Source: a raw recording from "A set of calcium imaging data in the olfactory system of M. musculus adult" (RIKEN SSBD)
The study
In vivo two-photon GCaMP imaging (Olympus FV1000) of the adult mouse olfactory system, from sensory neurons to mitral/tufted (M/T) cells, comparing activity during nasal airflow and during odors at several dilutions.

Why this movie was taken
It is one of many trials in a mixture and concentration series, with companion trials under periodic airflow (one artificial sniff per 0.6 s). Here the label indicates amyl acetate + valeraldehyde 'AAval' 1:100000 (proportions unknown) with continuous airflow; the odor itself may be pulsed. The olfactory bulb structures are inferred to be M/T dendrites in glomeruli; GCaMP variant and genotype are not recorded. Both panels show the same 509 x 24 µm strip, 0.66 µm per pixel. Top: fluorescence (gray). Bottom: dF/F against the mean of 33-38 s: black no change, red +30%, yellow +80%, white +150% or more, blue -25%, cyan -50%. The excerpt covers 33.0-82.9 s of a 309 s recording, 0.106 s per frame, each the mean of 3 scans. Stimulus times are unknown. There is no motion or bleaching correction, so drift and fading can alter dF/F; 4 µm blur limits fine detail.

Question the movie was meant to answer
Does M/T calcium signal change during this dilute mixture under continuous airflow, and if so when and where?

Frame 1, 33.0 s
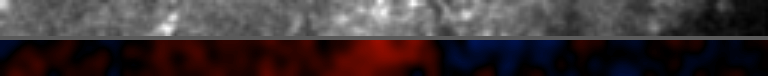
The strip probably crosses several glomeruli of the olfactory bulb, where mitral and tufted cells spread their apical dendritic tufts to meet the axons of olfactory sensory neurons. Axons entering one glomerulus generally come from neurons expressing the same odorant receptor. Their glutamate depolarizes the tufts, and calcium entering through NMDA receptors and voltage-gated channels brightens GCaMP, while periglomerular and short axon cells restrain both axons and tufts. In other work, sensory neurons also respond to mechanical stimuli, and airflow alone evokes broader bulb activity than odor does (PMC12506969). Here steady flow removes the sniff-like rhythm of the companion trials, so the trial asks whether a very dilute amyl acetate and valeraldehyde mixture shifts M/T calcium, and in which glomeruli.

The dendrites are not silent now. One domain about 75 µm wide, a plausible glomerular size, sits roughly 10% above its own 33-38 s mean, with patches near +15-18%, and stops abruptly at its border; the neuropil across that border is near or just below its mean. Tufts sharing an input are probably in a spontaneous or airflow-driven calcium rise. Because this frame belongs to the reference period, the map shows fluctuation around that mean, not a departure from rest, and no odor response can be inferred yet.

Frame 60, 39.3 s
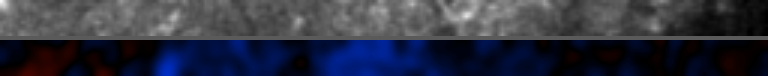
The tufts in the domain noted earlier keep passing calcium rises and falls rather than holding a plateau. From about 10% above their mean at 33.0 s they return to it by 34.1 s, then swing between about +9% at 35.1 s, -10% at 35.5 s, +10% at 36.3 s, -9% at 37.8 s and +9% at 38.4 s, and are about 10% low now. Falls within about a second fit input bursts ending, after which dendrites extrude calcium and GCaMP unbinds it.

The neighbouring neuropil rises with this domain at 35.1 s, but it leads at 38.0 s, near +8%, and has dropped to about -8% at 38.3-38.4 s while the domain is high. That supports separate glomerular inputs, and argues against focus shift or bleaching as the whole explanation, since landmarks stay in place.

The present dip is broader, taking in the intervening neuropil (about -6%) and a compact bright process, probably a dendrite or soma, about 100 µm away (about -10%). It could be a shared pause in drive, periglomerular inhibition or early odor suppression. One low moment among such swings cannot establish a response.

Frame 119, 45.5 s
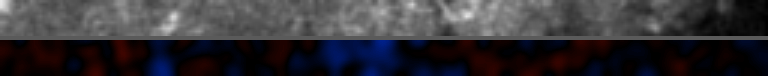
The M/T tufts keep swinging around their reference level, with no sustained odor response. The broad dip at 39.3 s reverses almost at once: the domain followed since the start reaches about +13% by 39.5 s, so lasting odor suppression is unlikely. It is near -7% at 41.4 s, jumps to about +13% at 42.2 s, falls to -8% by 42.7 s, rises again to 7-8% at 43.1-43.4 s and at 44.4 s, and is mildly low now. These swings are about as large as in the reference period, or slightly larger, and probably reflect brief bursts of airflow-driven or spontaneous input.

The neuropil across the curved process sometimes moves oppositely: slightly raised at 41.4 s and now, when the domain is low, and about -7% at 43.4 s, when the domain is high. It is near its mean at the 42.2 s burst, however, and over the whole record so far the two fluctuate independently. Separate sensory inputs therefore fit better than consistent inhibition of one glomerulus by the other through short axon or periglomerular cells. The curved process fades at 43.4 s as that neuropil dips, which would be expected if it is a labelled dendrite of the same glomerulus.

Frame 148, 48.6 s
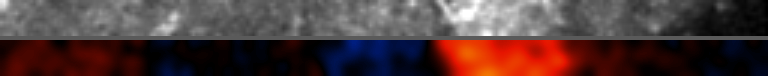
The neighbouring glomerulus, across the curved process from the domain followed so far, has gone into a strong calcium rise. Its tufts were about 7% low at 46.6 s, near their mean at 47.5 s, about +7% at 48.1-48.2 s and back at their mean by 48.5 s; in one 0.1 s frame they now reach roughly +35%, with patches from +25 to +45%, exceeding every earlier swing. The rise fills about 90 µm and stops sharply at both edges while landmarks hold position, so movement is an unlikely cause. The curved process brightens with it and so probably belongs to this glomerulus. Sensory axons sharing a receptor are probably firing together, their glutamate depolarizing the whole M/T tuft. The neuropil at the far end of the strip has just begun to rise as well, to about +7%. This is the first good candidate for an odor response, but a large spontaneous or airflow-driven burst remains possible.

The previously followed domain kept its own fluctuations (about -13% at 45.7 s, +10% at 47.2 s, +12% at 47.9 s) and is now about 5% low. Lateral inhibition could contribute to that small dip, but it lies within this domain's ordinary swings.

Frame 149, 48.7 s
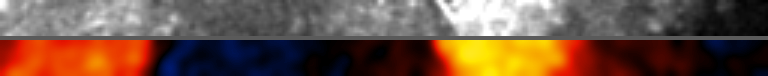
Calcium is now climbing in two separate sets of M/T tufts, making a shared sensory drive more likely than an isolated burst. The glomerulus that began rising first goes from about +35% to roughly +70%. A second domain, at least 100 µm wide and nearly 200 µm away at the far end of the strip, jumps from about +7% to +40% in a single 0.1 s frame. That speed across a whole domain suggests a synchronous axon volley, with glutamate depolarizing many tufts at once. The lag of about one frame could reflect receptors differing in odor sensitivity.

The same two domains begin a strong rise at 48.9-49.1 s in three companion trials with the same odorants, so the event is tied to the trial's timing and is probably the odor response. An airflow transient is a poor explanation: artificial sniffs in the periodic companions also drive the neuropil between the active domains, which here stays near or slightly below its mean. No blank trial is available to exclude a cue from odor delivery itself. Recruiting only two domains suits a very dilute stimulus; near threshold, an odorant typically activates a median of two glomeruli (PMC9352350).

The domain followed since the start goes only from about -5% to +3%, so the inhibition suggested for it does not deepen as its neighbour strengthens.

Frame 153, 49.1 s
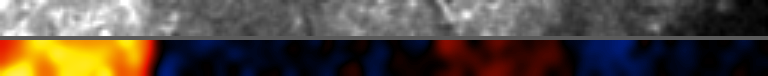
The two active glomeruli separate: M/T tufts in the first lose nearly all their calcium signal while those at the far end reach a higher peak and fall much less. The first glomerulus stays near its peak of about +70% until 48.8 s, then drops to about +50%, +20% and +7% in successive frames. Halving in about 0.1 s across the whole glomerulus means its drive stopped abruptly, at least for the moment, and shows how quickly extrusion and GCaMP unbinding can clear the signal here. The far domain instead climbs to about +95% at 48.9 s and has eased to about +70% now, so its input probably arrives later and lasts longer, or its tufts clear calcium more slowly.

Receptors can differ in sensitivity and timing, so one odor stimulus could produce both courses.

The neuropil between the active domains dips as they fire, by about 5-7% across its width and 10-15% close beside the far domain at 48.9 s, and recovers partly by now. Lateral inhibition through short axon cells would produce such a dip, and other work finds interglomerular inhibition of output neurons carried mainly by GABA (PMC7304284). The dip is small, however, and close to the size of earlier fluctuations.

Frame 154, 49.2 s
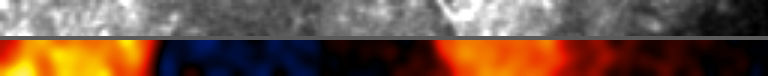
The M/T tufts of the first glomerulus fire up again: the whole tuft jumps from about +7% to roughly +48% in one 0.1 s frame and stops at its old borders. A jump this fast across the same area suggests a second synchronized volley from its sensory axons, so the drive had only paused.

The two strong upstrokes are about 0.6 s apart. The companion trials show a similar doublet in this glomerulus, including the other continuous-flow trial, so the timing is reproducible. Before the event, neither continuous trial carries the 0.6 s rhythm that swings this glomerulus by about 20% under artificial sniffs. A steady residual airflow rhythm is therefore not enough; a pulsed odor supply, or a breathing rhythm that matters only when odor is present, could set the interval.

The far domain eases only slightly, to about +60%, so the two glomeruli do not share one time course. The domain followed since the start is near its mean. The neuropil on the other flank of the active glomerulus goes from about -5% to +10%, fading with distance from the border as scattered light would, while tissue between the two active domains stays about 4-5% low.

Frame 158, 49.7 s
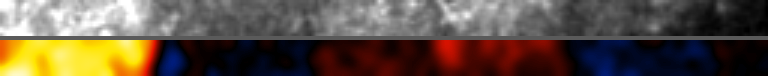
The M/T tufts of both active glomeruli have taken up calcium again, but on different time courses. The first glomerulus goes from +48% to a peak near +70% at 49.3-49.4 s, then falls through +65% and +36% to about +10% now, a second pulse much like the first. The far domain climbs from +60% to about +100% at 49.5-49.6 s, roughly 0.2 s later, and is still near +85%. The peaks are about 0.5 s apart in the first glomerulus and 0.6 s in the far domain, which strengthens the case for one pacing source. In the far tufts, longer transmitter release or slower calcium clearance lets the second input build on the first.

The neuropil between the active domains stays about 4-7% low from 48.7 to 49.6 s, then returns near its mean as the far domain begins to fall. Averaged over about a second this is lower than at any other time so far, and the companion trials show the same dip, reaching about 10-14% under artificial sniffs. Odor-linked lateral inhibition, probably through short axon and periglomerular cells, therefore looks real though weak. It is selective, because the domain followed since the start keeps its ordinary swings. The first glomerulus's other flank goes from about +11% to -4%, mostly following scattered light.

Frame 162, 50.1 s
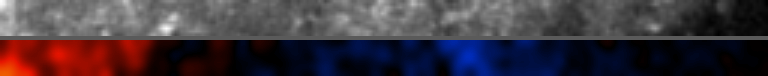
The M/T tufts are losing calcium in both active glomeruli, and no third volley has arrived. The first glomerulus drops from about +10% to -4% by 49.8 s, then to about -8%, lowest beside the curved process. Upstrokes at about 48.6 and 49.2 s would have put another near 49.8-49.9 s. The other continuous-flow trial also stops after two, whereas under artificial sniffs a smaller third pulse follows, so the remaining drive probably fell below what can fire this glomerulus without an added mechanical push.

The far domain falls from about +85% through +50% at 49.9 s to +20%, taking roughly 0.25 s to halve, against 0.1 s in the first glomerulus. Clearance can evidently be faster than this in M/T tufts, so the far tufts probably receive longer input, unless they clear calcium more slowly.

The domain followed since the start is about 7% low at 49.9 s and 4% low now, within its ordinary swings. Neuropil between it and the far domain rebounds briefly to about +5% at 49.9 s as the far domain falls, which fits release from inhibition and argues against a strip-wide focus change. A two-pulse response of about 1.2 s is clear; sustained odor drive is not.

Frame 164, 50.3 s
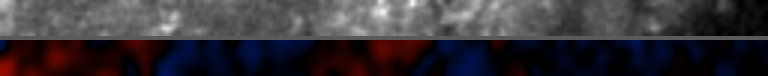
The M/T tufts of the far domain are finishing their burst: calcium falls from about +20% to +11% at 50.2 s and to a patchy +5% now, with a small pocket at its outer edge still higher. No new volley interrupts the decline, so calcium extrusion and GCaMP unbinding probably complete it. The first glomerulus is already back close to its mean, only slightly low beside the curved process, and it too gets no third volley.

The domain followed since the start turns from about -4% to +4% by 50.2 s and holds there, with patches near +10%, stopping near the curved process. That is well inside its reference swings, so it shows only that this tuft's ongoing fluctuations continue separately from the two responding glomeruli. Neuropil between it and the far domain is near its mean, so the dip that accompanied the response has ended. The two-pulse event has therefore largely finished, without sustained odor drive.

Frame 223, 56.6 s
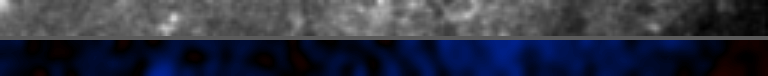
The M/T tufts have fallen quiet after the two-pulse event, and neither responding glomerulus fires another volley. The far domain is back at its mean by 50.4-51.4 s and drifts only a few percent around it afterwards. The first glomerulus averages about 6% below its mean, with brief lows near -10 to -12% and returns to or above its mean, as at 52.7 s, and is near -8% now.

That average needs no special after-effect of odor. The first glomerulus was already sliding by nearly 3% per 10 s before the event, alongside slower falls in other domains, and its level now lies on the same slope. Bleaching or another slow change probably sets much of the offset, while its brief lows probably reflect fluctuating sensory drive or local inhibition.

The domain followed since the start is at its quietest: from about 51.3 to 56.3 s its swings shrink to a little over half their usual size. Reduced ongoing input is likely, but the other continuous-flow trial shows no such lull, so it is probably not an odor after-effect. Sustained odor drive remains unsupported.

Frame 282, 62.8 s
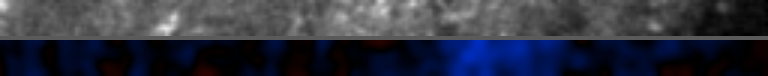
The M/T tufts of the domain followed since the start resume firing calcium bursts. From about 14% below their mean at 56.9 s they jump to about +12% at 57.2 s and stay raised until 57.7 s, then slip to about -6% by 58.7 s. After a smaller rise near 60.6 s, two sharp bursts follow: about +13% at 62.0 s, -12% at 62.3 s, and about +16% at 62.6 s, among the largest swings so far. Each fills the tuft and stops sharply at the curved process, so they probably reflect input confined to one glomerulus. The pair about 0.6 s apart recalls the spacing of the odor-linked volleys, but no steady rhythm accompanies it.

The first glomerulus keeps dipping to about -12 or -13% (58.7, 59.8, 61.3, 62.6 s) and returning close to its mean (58.1, 60.8 s). One low coincides with its neighbour's 62.6 s burst but others do not, so inhibition by that burst cannot explain them all. The curved process fades in these lows while the other landmarks keep their own brightness, which fits calcium in a dendrite of this glomerulus better than axial motion. Intermittent sensory drive or presynaptic inhibition, on a slowly falling baseline, fits; odor suppression is not shown.

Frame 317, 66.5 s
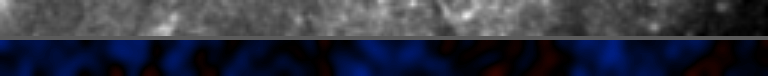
The M/T tufts of the domain followed since the start pass two more small calcium rises, while the two glomeruli that responded earlier produce no new volley. The signal reaches about +7% at 64.5-64.6 s, falls to -10% by 64.9-65.0 s, recovers to about +9% at 65.4 s, and after a last small rise at 66.2 s is about 5% low now. Rises of a few tenths of a second that stop at the glomerular border probably reflect separate short runs of airflow-driven or spontaneous sensory input; they stay within the reference swings.

The first glomerulus is about 11% low at 64.5 s as its neighbour rises and returns to its mean at 64.7 s as the neighbour falls, but it then sinks to about -14% at 65.8 s, when the neighbour is quiet, and is back at its mean now. Its lows therefore follow no fixed relation to that domain. This weakens neighbour-driven inhibition, and the repeated returns argue against bleaching as their cause. Its own fluctuating drive, or local presynaptic inhibition, fits better. The far tufts stay within a few percent of their mean, so sustained odor drive remains unsupported.

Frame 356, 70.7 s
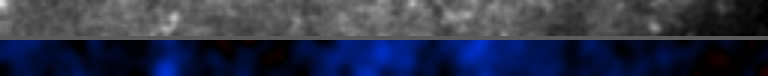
The M/T tufts of the domain followed since the start fire one clear burst and then alternate between lows and a smaller rise, while the glomeruli that responded earlier stay without a new volley. The domain jumps to about +13% at 67.6 s and is near its mean by 67.9 s. It sinks to about -11% at 69.3 s, rises to +9% at 69.7 s and is about -11% again now, so this is not one prolonged shared low.

The first glomerulus is near its mean at 68.7 s and about 10% low now, deepest beside the curved process, so both glomeruli are low together at this moment. Given how independently they have moved, this may be chance overlap of two separate inputs; a brief joint loss of airflow-driven drive is also possible. The compact bright process is about 12% low, as at 39.3 s. It varies independently of the curved process, so one axial shift of the whole field is unlikely to explain both, though slight local movement at either remains possible. The far tufts are only mildly low. Neither odor excitation nor lasting suppression is established.

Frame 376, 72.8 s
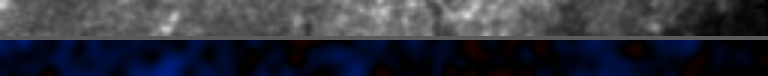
The M/T tufts of the domain followed since the start break out of their low with one brief calcium burst. They climb from about 11% below their mean at 70.7 s to +4% by 71.2 s, jump to about +17% at 71.3 s, with patches near +25%, and are already at -7% by 71.8 s. The rise fills the tuft and stops sharply at the curved process, so its sensory axons probably fired one short synchronized volley, after which extrusion and GCaMP unbinding cleared the signal. This is the largest swing of this domain so far, though still several times smaller than the two-pulse response of its neighbour. No second pulse follows; instead the tufts sink to about -13% at 72.0 and 72.3 s before nearing their mean now. Inhibition recruited by the burst, or a pause in sensory drive, could produce that undershoot.

The first glomerulus is about 12% low at 71.0 s, 7% low at the burst's first frame and 2% low at 71.4 s, without a burst of its own. Its recovery while its neighbour is most active again argues against simple mutual inhibition. The far tufts stay mildly low. This looks like spontaneous or airflow-driven input to one glomerulus; sustained odor drive remains unsupported.

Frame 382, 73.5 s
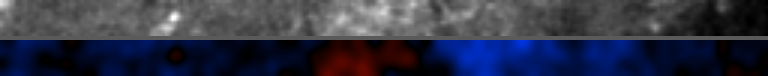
The M/T tufts of the domain followed since the start make a small recovery as the first glomerulus sinks. The domain, about 9-11% low at 72.9-73.0 s, eases to -4% by 73.3 s and reaches about +5% now, with patches near +10%, ending at the curved process. A step of this size is ordinary for this tuft and well below its burst near 71.3 s, so it probably reflects weak resumed input rather than a strong synchronized volley.

The first glomerulus goes from its mean at 72.8 s to about -11% at 73.3 s and -13% now, near -20% in its lowest patches. Its fall starts while its neighbour is still below its mean, so M/T output from that small rise is unlikely to trigger it. Sensory axons could recruit periglomerular or short axon cells directly, or its own drive may have dropped. At 71.4 s it recovered during its neighbour's burst, so inhibition is not consistent. The curved process fades with it, while the compact bright process keeps its full brightness, which points to calcium in that glomerulus more than to axial motion. The far tufts stay mildly low, without odor-like recruitment.

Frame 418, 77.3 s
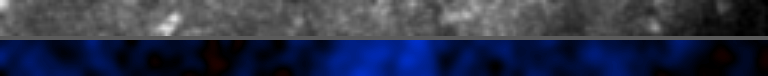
The M/T tufts of the two neighbouring glomeruli keep falling and recovering at different moments, without a strong volley. The small rise at 73.5 s is over by 73.7 s, so its sensory input was brief. The followed domain then stays within a few percent of its mean, apart from rises of about 5% at 75.6 and 76.1 s, until it drops to about -11% at 76.4 s and, after a short recovery, to -14% now.

The first glomerulus makes several separate dips to about -13 or -14%, near 75.0, 75.6 and 76.6 s, recovering within a few tenths of a second each time and reaching its mean at 76.8 s; it is only mildly low now as its neighbour dips. None of these lows needs a strong burst next door, so separately fluctuating airflow-driven input or local presynaptic inhibition fits better than steady mutual inhibition. Rapid reversals argue against bleaching as their cause. The compact bright process dims at 74.1 s while the curved process does not follow it, so general axial motion is unlikely, though local movement cannot be excluded. The far tufts stay mildly low, leaving odor drive or lasting suppression unsupported.

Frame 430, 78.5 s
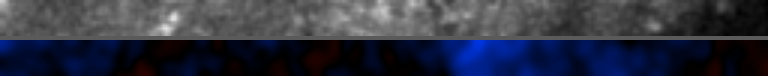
The M/T tufts of the first glomerulus lose calcium again while the domain followed since the start recovers unevenly. That domain climbs from about 14% low to near its mean by 77.8 s, slips to about -8% at 78.0 s, reaches a weak +4% at 78.3 s and is back near its mean now. The first glomerulus is about 3% low at 77.7 s and drops to about -14% at 78.0 s, partly recovers at 78.2 s, and is near -11% now, with patches near -20% beside the curved process. Both glomeruli sink together at 77.9-78.0 s, before the neighbour's weak rise, so that rise cannot have triggered the fall; reduced sensory drive or presynaptic inhibition remains more plausible.

The 78.3 s rise is too small to count as a burst. It coincides with slight rises in the intervening neuropil and the compact bright process, which had dimmed at 77.9-78.1 s. Brief shared input is possible, and slight local movement at the bright process may contribute. The far tufts stay mildly low, so there is still no odor-like recruitment.

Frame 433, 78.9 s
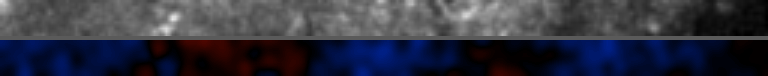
The M/T tufts of the first glomerulus abruptly regain calcium: they stay about 11-12% low through 78.8 s, then reach their mean, with small patches just above it, in one frame. A jump across much of the tuft suggests that its sensory axons fired again. The curved process sharpens with it, as it also does when this glomerulus fires strongly, so it is probably one of the dendrites taking up calcium. Recovery only to the mean makes this a return of ongoing drive, not a response.

The neuropil between the compact bright process and the domain followed since the start is slightly raised, by about 2-4% on average, from 78.7 s to now, with patches a little higher. The rise is barely above this region's noise. The region spans about 80 µm, however, and follows artificial sniffs as one block in the periodic companion trials, so it probably includes a glomerulus with its own airflow-sensitive input.

The domain followed since the start sinks to about -6% by 78.8 s and -8% now, beginning before the first glomerulus recovers, so that recovery did not start the fall. All these changes are small. The far tufts remain about 5% low, without odor-like recruitment.

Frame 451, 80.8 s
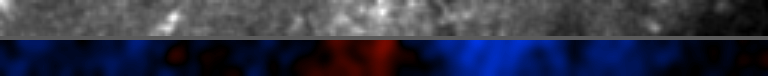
The M/T tufts of the first glomerulus lose calcium twice, so their recovery at 78.9 s was brief. They are about 12% low at 79.3-79.4 s, ease to -4% at 80.1 s, then reach about -14% now, with patches near -20%, among their deepest lows. The domain followed since the start falls to about -12% at 79.4 s, reaches +6% at 79.7 s, dips to -9% at 80.1 s, and peaks at about +7% at 80.7 s, with a patchy rise persisting now.

The two are low together at 79.4 s but opposed at 80.1 s and now, so no fixed relation links them. The second fall of the first glomerulus is under way at 80.5 s, while its neighbour is only near its mean, so its neighbour's rise probably did not start it, though inhibition could deepen it. The intervening neuropil changes by only a few percent.

The curved process is clearer at 78.9 and 80.1 s, when the first glomerulus is higher, and fades now, while the compact bright process stays at its usual brightness. Calcium in a dendrite belonging to that glomerulus explains this better than axial motion of the whole field. The far tufts remain mildly low, without odor-like recruitment.

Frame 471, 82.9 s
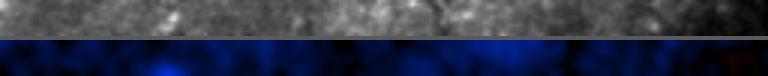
The M/T tufts of the domain followed since the start end with one more calcium burst that does not recruit their neighbours. Their signal is near its mean at 81.5 s and about 12% low at 82.1 s, then reaches about +12% at 82.6 s, ending sharply at the curved process, and is slightly low now. A rise and fall within about half a second probably reflects a short synchronized sensory volley, then extrusion and GCaMP unbinding.

The first glomerulus is about 14% low at 81.2 s, eases to -6% at 81.6 s and returns to about -15% at 82.2 s, when its neighbour is also low. It sinks no further during the burst, which again argues against simple neighbour-driven inhibition. Much of its offset by now belongs to a slow decline shared, at smaller size, by the far tufts and flanking neuropil, which are about 5% low; bleaching probably contributes.

The 48.6-50.3 s two-pulse event thus remains the only strong M/T response in this record. Its match in timing and place with the companion trials makes odor its probable cause, while the later record shows mainly glomerulus-specific ongoing activity.

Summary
Sensory axons sharing a receptor release glutamate onto M/T tufts in one glomerulus. The resulting calcium entry brightens GCaMP, while local interneurons can restrain axons and tufts. Here, sharply bounded domains, probably glomeruli, mostly follow separate time courses. From 33.0 s, the domain on one side of the curved process fluctuates irregularly by about 10% around its mean.

At 48.6 s its neighbour, the first strongly active glomerulus, rises abruptly, joined at 48.7 s by a far domain nearly 200 µm away. The first glomerulus peaks twice (48.8 and 49.3-49.4 s, about +70%), almost returning to its mean between pulses. The far domain peaks near +95% at 48.9 s, falls only to +60%, and reaches +100% at 49.5-49.6 s. The neuropil between them dips by about 5% meanwhile. The event is over by 50.3 s.

Afterward, the originally followed domain is quiet until about 56 s, then fires brief bursts of 12-17% (57.2-57.7, 62.0, 62.6, 67.6, 71.3, 82.6 s). The first glomerulus dips repeatedly to about -10 to -15% on a baseline that was already declining slowly before the event; bleaching probably contributes.

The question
M/T calcium clearly changes between 48.6 and 50.3 s, in the first glomerulus and the far domain. The frames at 48.7, 49.1, 49.2 and 49.7 s show it best: these rises are several times larger than any other swing, keep sharp borders and spare the originally followed domain. The same two domains give the same double pulse, starting at 48.9-49.1 s, in three companion trials with these odorants, under both steady and periodic flow. The event is therefore tied to the stimulus schedule and is probably an odor response. A simple airflow transient is unlikely, because artificial sniffs also drive the intervening and flanking neuropil, and here the intervening neuropil falls while the flank shows only a weak, graded rise. Stimulus times are not recorded and no odor-free trial is available, so a cue from odor delivery is not excluded. The response does not recur by 82.9 s, and this excerpt may hold only one presentation. The later lows do not establish odor suppression.

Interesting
1. Two volleys arrive about 0.5-0.6 s apart in this trial and in the companions, although the steady-flow trials show no such rhythm outside the event. A pulsed odor supply or breathing that matters only when odor is present could pace them. I am confident of the doublet but not of its source. Recording respiration, nasal pressure and valve timing would test this.

2. The first glomerulus nearly resets between pulses, halving its signal in about 0.1 s, whereas the far tufts take about 0.25 s and retain calcium. Longer input from more sensitive receptors, weaker presynaptic inhibition or slower clearance could differ. The contrast is clear but its cause is uncertain. Imaging axonal glutamate and M/T calcium together, with and without GABA-B block, would help separate these causes.

3. The neuropil between the responding domains is suppressed during the response in all four trials, most strongly under artificial sniffs, while the originally followed domain is largely spared. Selective inhibition through short axon or periglomerular cells would fit other work in which lateral inhibition comes from only a few surrounding glomeruli (PMC6367436). Here the dip is small, so my confidence is moderate. Silencing those interneurons, with blank trials, would test it.

